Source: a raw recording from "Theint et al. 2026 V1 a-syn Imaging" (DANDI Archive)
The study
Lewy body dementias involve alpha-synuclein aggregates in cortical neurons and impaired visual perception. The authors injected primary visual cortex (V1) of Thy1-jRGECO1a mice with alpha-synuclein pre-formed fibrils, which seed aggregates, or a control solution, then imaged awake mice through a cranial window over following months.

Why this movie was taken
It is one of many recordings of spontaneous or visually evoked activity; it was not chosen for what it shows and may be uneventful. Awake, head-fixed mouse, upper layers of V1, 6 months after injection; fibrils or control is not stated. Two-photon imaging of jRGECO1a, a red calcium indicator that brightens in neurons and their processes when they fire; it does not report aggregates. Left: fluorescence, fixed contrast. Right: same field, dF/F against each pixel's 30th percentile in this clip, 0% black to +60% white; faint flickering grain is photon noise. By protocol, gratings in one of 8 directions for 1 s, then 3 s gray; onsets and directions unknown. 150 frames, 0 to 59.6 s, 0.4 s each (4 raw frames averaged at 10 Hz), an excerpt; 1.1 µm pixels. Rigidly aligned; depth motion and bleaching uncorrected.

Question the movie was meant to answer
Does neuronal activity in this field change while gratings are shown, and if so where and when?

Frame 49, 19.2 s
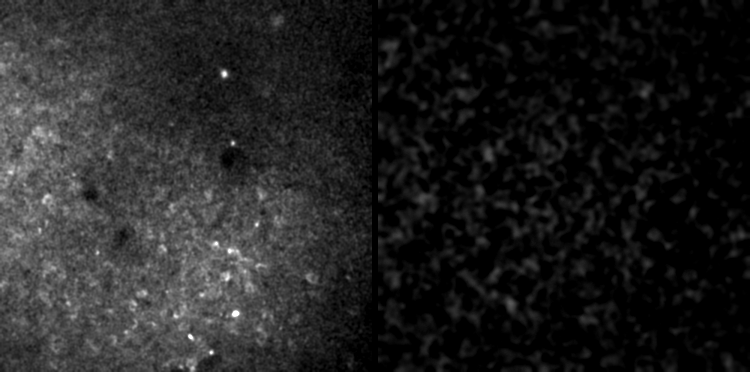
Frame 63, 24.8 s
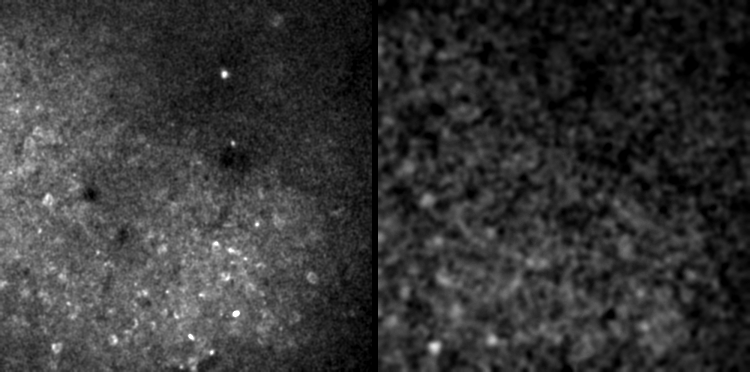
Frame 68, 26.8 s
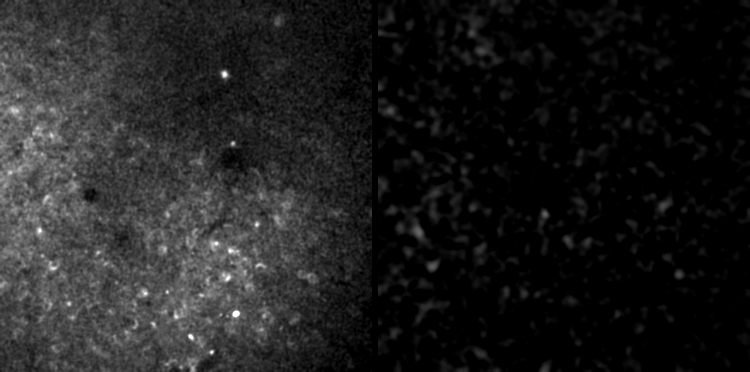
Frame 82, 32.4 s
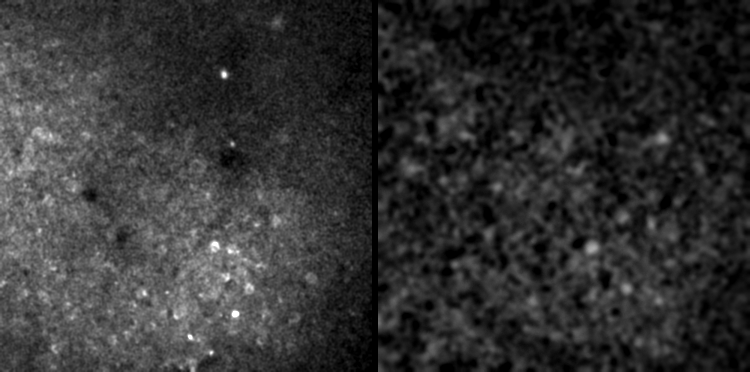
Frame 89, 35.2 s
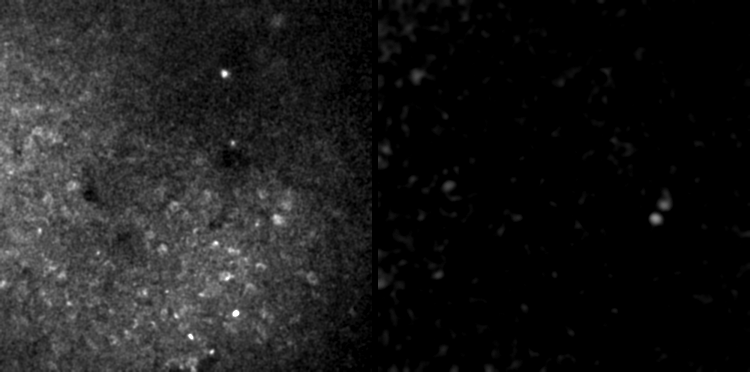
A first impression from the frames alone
The same two neurons answer in slots 32 s apart although the neuropil is high once and depressed the other time. Seen: at 18.4 s a strong soma and a weaker one just beside it rise on a raised neuropil. At 50.8 s spots at the same two positions, in the same strength order, rise on a nearly black dF/F field. By the notes the aftermath also differs: the field is near baseline at 19.2 s but about 12% below at 51.6 s. The 10.4 and 42.4 s slots likewise share cells, yet the field is about 11% low at 11.6 s and only at baseline at 43.2 s. Inference: the selected cells seem set by the stimulus, while the pooled level and lull depth vary separately, perhaps with arousal. The lull would then not simply be inhibition recruited by the responding cells.

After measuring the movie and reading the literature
Same two neurons reply despite different background brightness
Two neighbouring neurons in a mouse's visual cortex lit up again 32 seconds later, one full cycle of the eight stripe directions, although the glow of the tissue around them was high the first time and low the second; too few repeats were filmed to show that the background varies independently of the stripes.

What cannot be tested comes first. There are at most two passes through the directions and no pupil, running or onset records, so arousal and per-direction regression are out of reach. With seven pairs, my test would find a direction-fixed half of the lull variance only 33% of the time.

The two neurons are real. With local background subtracted, the stronger rises 52-60% at 18.4-18.8 s and 38% at 50.8 s; the weaker rises 27% both times, while the surround is 9-10% high at 18.4 s and 7-8% low at 50.8 s. Without subtraction the repeat is only 3.5 and 2.3 SD. The field levels in the note are also correct.

Recurrence exceeds chance: population similarity is highest at exactly 32.0 s, one cycle of eight 4 s trials, and 7 of 7 slot pairs agree (corrected p 0.0002). It holds in 2 of 4 other grating movies, is unclear in one, fails in one from the same mouse, and is absent in the black-screen movie. A fixed order of directions is inferred.

The repeat is narrow. Of ten responders four return above threshold, and only the two named cells respond best in the matching slot; the strongest of the ten does not return.

Lull depth does not repeat over seven pairs (p 0.88), with the low power above. It does not deepen with response: over 74 slots in five movies the relation is weakly opposite (r 0.26, p 0.03), though slow indicator decay could cause that. A lull follows 12 of 15 slots, so it is partly stimulus-locked, yet equally deep dips occur on the black screen. Its cause is untested.

Could processing have made this? Alignment: residual in-plane shifts are at most 0.57 px. Averaging four raw frames blurs timing to 0.4 s and can shift which frame holds a peak or minimum, but cannot create recurrence at 32 s. The 60 s excerpt limits each direction to two showings at most. The percentile baseline makes lulls black in the dF/F panel, so I used the fluorescence panel. A single plane leaves motion in depth uncorrected: the pooled signal scales with brightness even in vessel gaps, and inactive structure follows at 0.57, so part of it may be optical. The two-cell recurrence does not depend on this; the lull claim does.

The principle is known. The nearest paper opened, PMC6510533, shows ongoing fluctuations adding to visual responses independently of the stimulus. PMC5519560 found neuropil responses more reliable than somata, which goes against the reading here. What is left is a two-cell illustration.

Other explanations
1. Inhibition recruited by the responding cells sets lull depth (about 15%). Against: the 74-slot relation has the wrong sign. Not excluded: slow indicator decay after strong responses would lift the following frames and could hide it; unseen inhibitory cells.
2. Pooled level is largely optical, e.g. motion in depth (about 25%). For: the change is proportional to local brightness everywhere (r 0.94, intercept about 0), dark vessel gaps included (slope 1.03-1.12), and static structure away from active cells follows at 0.57 +/- 0.03 (pure multiplicative control 0.97). Against it as the whole: 0.57 is below 1; two small static spots do not scale (0.02 +/- 0.45 and -0.06 +/- 0.62, imprecise); in-plane shifts are tiny; the 4 s rhythm ranks first or second in 5 of 5 grating movies and 11th in the black-screen movie, though stimulus-locked movement of the mouse could do that too. Additive screen light would not scale with brightness.
3. Pooled level changes the responses, so the two do not vary separately. For: onset level and summed response, rho 0.70, p 0.003; the repeat on the low field is weaker. Against: background threshold crossings also follow pooled level (rho 0.8); threshold-free partner responses show no consistent link (rho 0.55, -0.03, -0.28, 0.02, -0.39). Cannot tell.
4. Lull depth is fixed by direction but masked by noise: not excluded, see power.
5. Chance recurrence of active cells: rejected for the population.

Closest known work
Nearest: PMC6510533 (eLife 2019; opened, passages). In mouse cortex, ongoing fluctuations continue during visual responses, are often as large, add linearly and vary by trial independently of the stimulus. Same: response plus independent pooled fluctuation. Differs: widefield and bilateral; no single somata, no post-grating lull. It needed no pupil term, so arousal is not required. Left as new: only the two-cell example and the lull.
PMC5519560 (2017; opened, passages): two-photon neuropil in mouse V1 during gratings; coherent stimulus-independent fluctuations over 200 um. Differs: neuropil responses there are more reliable than somata, which goes against the reading here that the pooled level is the less repeatable part.
PMC4534383 (2015; opened, passages): additive and multiplicative shared variability in visual cortex.
PMC8397750 (2021; opened, passages): V1 episodes with stable timing and variable gain; natural movies, across weeks.
PMC8643497 (abstract only): alpha-synuclein cortical dysfunction; not about this.

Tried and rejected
Brightest static spot as brightness control: saturated, unusable; first in-plane shift measurement failed on a software error, later done. Pooled recurrence at 32 s in the main movie: r 0.20, null SD 0.19; in 16236191 it is high (0.42; onset-level pair r 0.72), which goes against 'pooled level never repeats'. Threshold counts against pooled level: confounded. Lull pair correlation in the main movie is negative in every window (-0.70 to -0.81, p 0.04 to 0.14; -0.97 for minima) but +0.25 to +0.47 in 16236222; not treated as a finding. First report's '3 of 4 movies repeat' reduced to 2 of 4 after phase correction.

